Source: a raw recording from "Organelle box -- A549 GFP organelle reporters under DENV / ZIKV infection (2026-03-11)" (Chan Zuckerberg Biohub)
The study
Live A549 human lung adenocarcinoma cells, each well carrying one GFP-tagged organelle marker, were imaged in 3D every 6 hours on a spinning-disk confocal, either uninfected (two replicate wells) or infected with Dengue or Zika virus. The collection allows organelles to be compared across these conditions.

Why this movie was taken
It is one field of an uninfected control well (B2), one of 17 uninfected fields with this marker. Left panel: GFP-tagged LAMP1, a marker for lysosomes, as a maximum projection that may not span the full cell depth, shown with gamma 0.7; the brightest parts can saturate. Right panel: label-free phase of the same field, one plane, reconstructed from brightfield. Both are grey; no channel marks nuclei or infection. Scale 0.353 µm per pixel. Only 4 frames, at 0, 6, 12 and 18 h after the first frame; in the infected wells, filming began a few hours after virus was added. Cells can move, divide or detach unseen between frames. Contrast is fixed; bleaching, drift and focus are not corrected. The field was not chosen for what it shows and may be uneventful.

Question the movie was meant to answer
Without virus, how do the LAMP1 signal and the cells' number, shape and position compare from frame to frame over 18 h?

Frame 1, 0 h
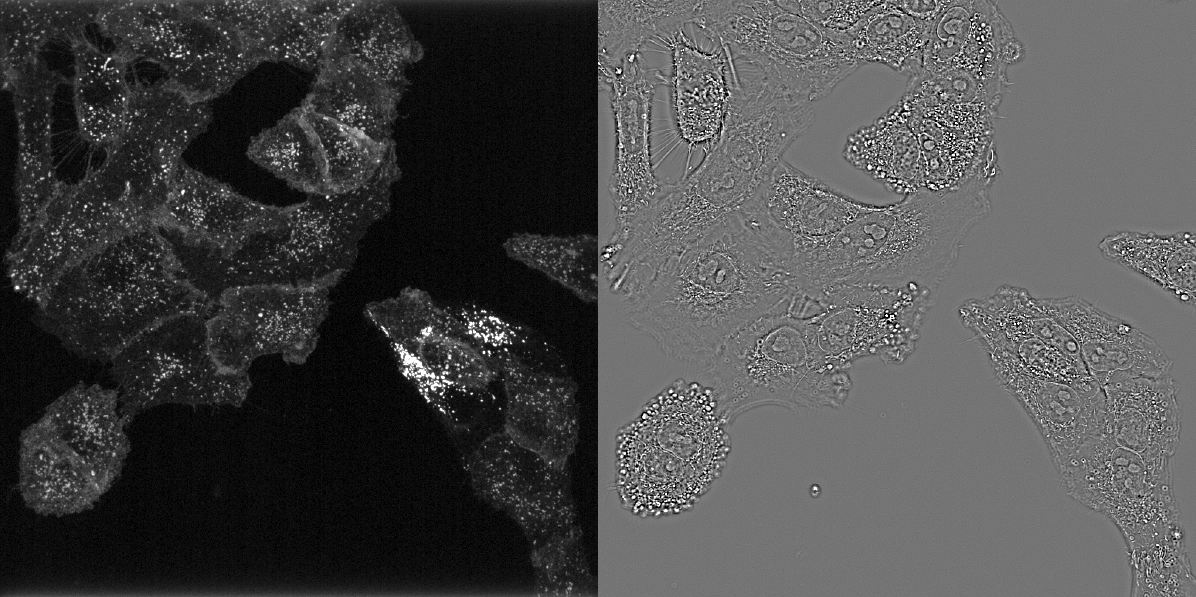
These A549 lung carcinoma cells carry GFP on LAMP1, a heavily glycosylated protein of the lysosomal limiting membrane. Newly made LAMP1 leaves the Golgi for late endosomes and lysosomes, partly by way of the plasma membrane, so puncta report these degradative compartments, while their number and brightness also depend on how much tagged protein each cell makes. Lysosomes move along microtubules, gathering near the nucleus or dispersing outward with nutrient state and trafficking load. This uninfected well shows how much that pattern and the cells change without virus.

At the start the cells form loose epithelial islands with open substrate between them, leaving room to spread, migrate and divide. Most hold many small, separate puncta, denser around the nucleus but reaching into thin lamellae, and a fainter signal along cell edges and contacts fits a plasma-membrane pool of LAMP1. In the smaller island, one or two cells have far brighter, crowded puncta than their neighbours, probably from higher reporter expression, although lysosome expansion is possible. Most cells are flat with clear nuclei and nucleoli in phase. A few are compact and granular, including two tightly apposed pairs that could be recent daughters, and a narrow cell is tethered by fine fibres, suggesting its margin has retracted.

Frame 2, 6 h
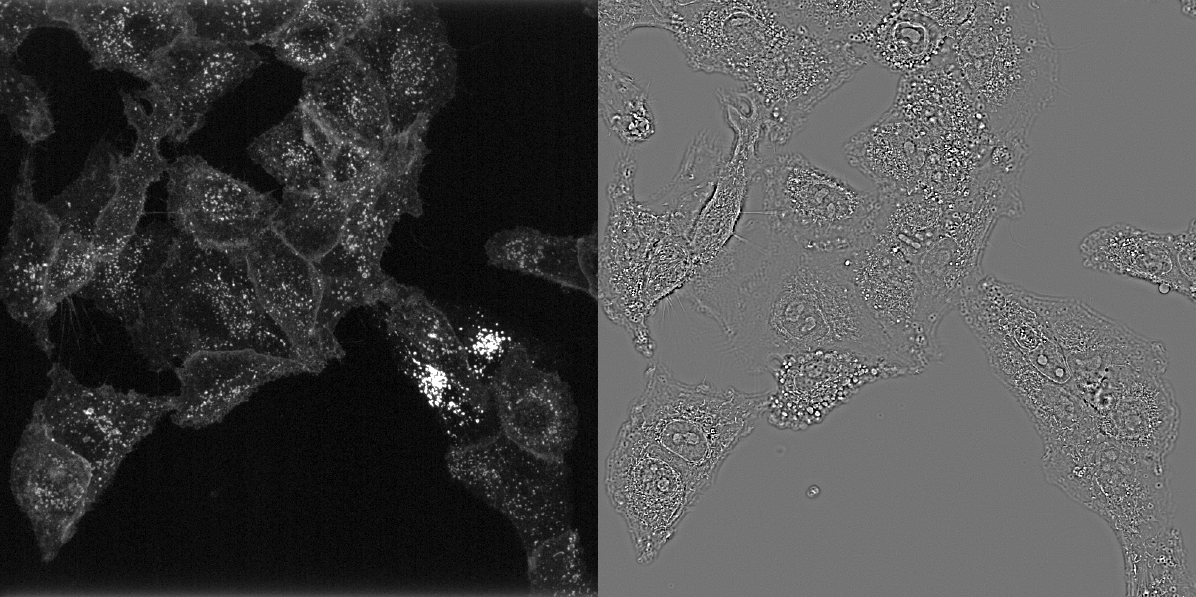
The cells have remodelled the islands by spreading and crawling, with most keeping a similar scatter of LAMP1 puncta. The compact pair below the large island has flattened into two cells with clear nuclei and a sharp shared border, and one now reaches a neighbour. That fits daughters re-spreading after division but does not prove it, because no mitosis was caught and a lone cell at the lower margin has meanwhile become just as compact and granular. Compaction and spreading therefore go both ways, with or without a partner. The large island has extended until it touches the smaller one, while cells on its opposite side have pulled apart, leaving open substrate and fine retraction fibres. This probably reflects uneven adhesion and contraction; overall the cells cover slightly more of the field, about 55% against 52%.

In the brightest cells, puncta that lined the island's edge have drawn inward, and both groups of very bright puncta are more compact than before, plausibly by dynein-driven transport, although the cells also changed shape. A few puncta elsewhere are now small rings, as expected for LAMP1 on the limiting membrane of enlarged late endosomes or lysosomes. Six-hour gaps make some cell identities uncertain.

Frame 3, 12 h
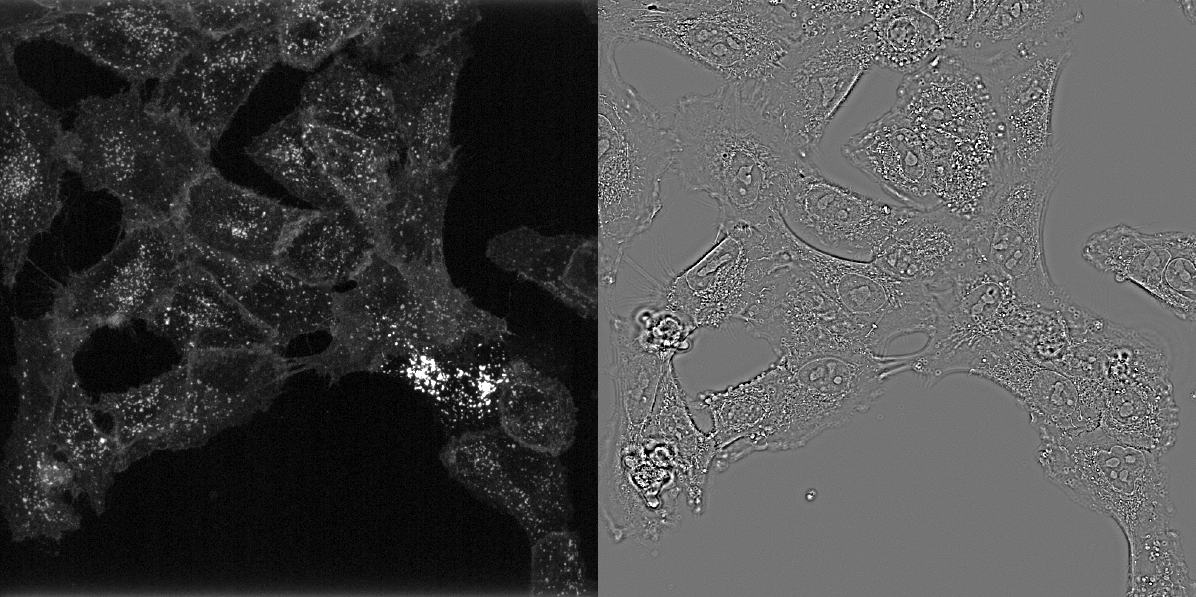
The islands have knitted into a more continuous network as cells spread and crawled into the gaps, and they now cover about 60% of the field. The smaller island is joined to the larger by a broad cellular bridge, and smooth, concave edges around the remaining openings suggest contractile actin cables under tension. Fine strands still span one gap. Where the compact, granular cell sat at the lower margin, cells are now flat with clear nuclei, so it probably re-spread, though identities there are uncertain.

LAMP1 puncta remain numerous and mostly perinuclear. In one central cell, puncta scattered over the nuclear region have gathered into a tight juxtanuclear cluster, as expected if dynein carries lysosomes toward the microtubule-organising centre. The very bright puncta still form two groups about 22 µm apart and nearly as compact as at 6 h, with a few more lying between them, so the inward shift there has largely held while the cells around them moved.

Two refractile, blebbed clumps, roughly 15 and 20 µm across, have appeared at the left side. The larger lies where one cell of the flattened pair had its nucleus and carries hazy, bright LAMP1 signal. That cell may have died, but a corpse or fragments settling on a living neighbour would look the same, and no death marker is present.

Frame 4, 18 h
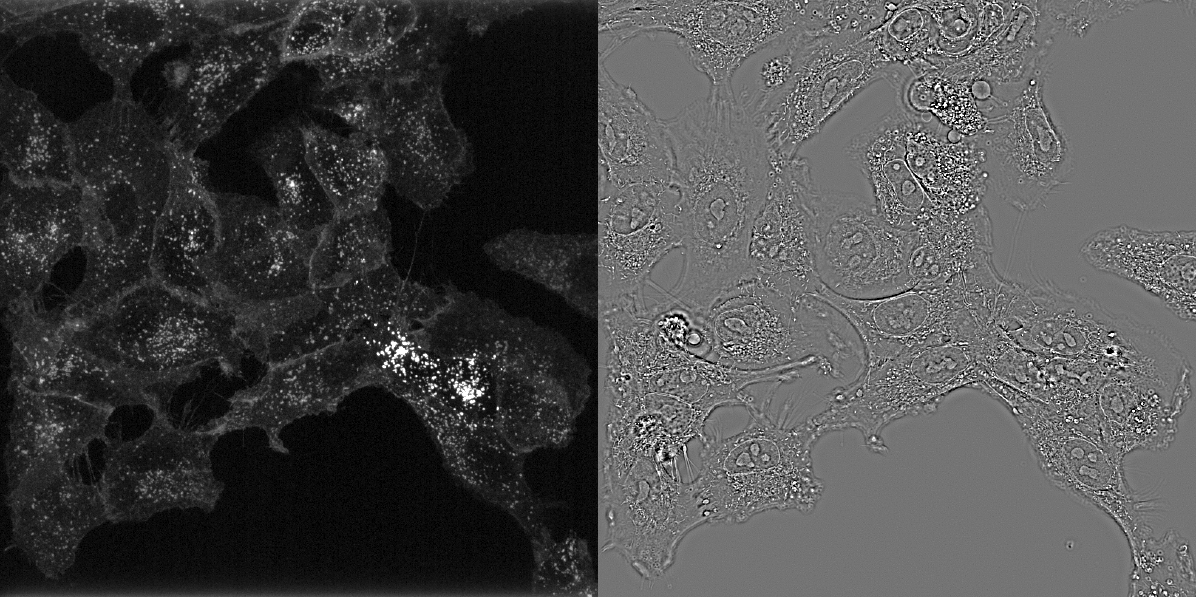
The cells keep trading contacts rather than simply closing up, while their cover of the field rises further, to about 65%. A cell with a broad perinuclear field of LAMP1 puncta now occupies most of the opening beside the refractile clumps, while smaller gaps have opened nearby, crossed by fine retraction fibres. Along the network's outer free edge, continuous at 12 h, the cells have parted: one has drawn away, leaving a long thin tether. Contraction outpacing adhesion is a likely cause, so the network joined at 12 h was not a stable endpoint.

Lysosomes keep a mostly perinuclear scatter, with tight juxtanuclear clusters in a few cells. The very bright puncta are still in two groups, now about 26 µm apart and one of them slightly looser, which fits two cells that each keep their own lysosome pool as they shift.

Beside the upper opening, a granular cell that lay flat against its compact neighbours at 12 h is gone from its place; a shrunken, densely granular body with large clear blisters and bunched LAMP1 puncta sits there instead. That cell has probably retracted and may be dying, though its identity was not followed. The two refractile clumps remain among flat, intact cells, the lower one smaller and less refractile. Scattered death is therefore plausible but unproven without a marker. Any infection effect must exceed this baseline of turnover in shape and lysosome position.

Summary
LAMP1 marks the limiting membrane of late endosomes and lysosomes, which motors carry along microtubules while the cell's actin cytoskeleton spreads, crawls and contracts. At 0 h the A549 cells formed loose islands, mostly with scattered, mainly perinuclear puncta; one or two cells were far brighter. By 6 h the compact pair below the large island had flattened, possibly daughters re-spreading, and the two islands touched as cells elsewhere pulled apart. By 12 h a broad cellular bridge joined the islands, one central cell had a tight juxtanuclear LAMP1 cluster, and two refractile, blebbed clumps had appeared, the larger where one of the flattened pair had been. By 18 h one cell had filled most of the opening beside those clumps, the network's continuous outer edge had parted, leaving a thin tether, and a blistered body had replaced one granular cell beside the upper opening. The very bright puncta stayed in two groups throughout, 22 to 26 µm apart, becoming more compact from 0 to 6 h. Cell contacts formed and broke, and lysosome placement shifted within cells, without virus; motors and contractility are inferred.

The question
The movie answers partly. All four frames show a persistent pattern of many, mostly perinuclear LAMP1 puncta, with no population-wide collapse or dispersal. Individual cells vary, notably the brightest ones and those with tight clusters. Cells cover steadily more of the field, about 52, 55, 60 and 65%. Mean LAMP1 signal over the covered area falls by about a fifth, while the field total stays within about 2%. Spreading and thinning of the cells would explain this, but so could bleaching offset by newly made protein or cells entering; the mean also fell, by about 18 to 34%, in three other uninfected fields. It is therefore no sign of lysosome loss, and saturation and an incomplete projection prevent a true total. Cell shape and position change substantially across every interval. Cell number looks similar or modestly higher by eye, but overlapping outlines and traffic across the field's borders prevent a firm count. No mitosis was caught, and death is only suggested at 12 and 18 h. One field cannot define the uninfected range: cover rose in two of the other three fields and fell in one.

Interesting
First, a compact, granular group beside the upper opening persists through 12 h; by 18 h two of its cells remain, and a shrunken, blistered body with bunched LAMP1 sits where a third had been. Persistent compaction weakens the recent-daughter reading for this group, and one member has probably retracted or begun to die. The granules could be lipid droplets, lamellar bodies or surface blebs. Confidence is moderate in the loss, low in its cause. Lipid and ABCA3 staining, a caspase reporter and faster imaging would test this.

Second, very bright puncta stay confined to two groups in a small part of the smaller island for 18 h, suggesting a lasting cell-specific difference in reporter dose or lysosome content. Confidence is high in the pattern, low in its cause. Comparing GFP with endogenous LAMP1, LysoTracker and cathepsin activity would separate these.

Third, refractile clumps persist among flat cells from 12 to 18 h, and the lower one, bright in LAMP1 at 12 h, is smaller and less refractile by 18 h. Neighbours could be engulfing dying cells, as airway epithelial cells can (PMC7448217), but overlap, drift out of focus or shedding is equally possible. Similar blebbed bodies occur in other uninfected fields, so they are not a mark of infection. Confidence is low. Annexin V, a membrane marker and 3D imaging every few minutes would distinguish uptake from overlap.

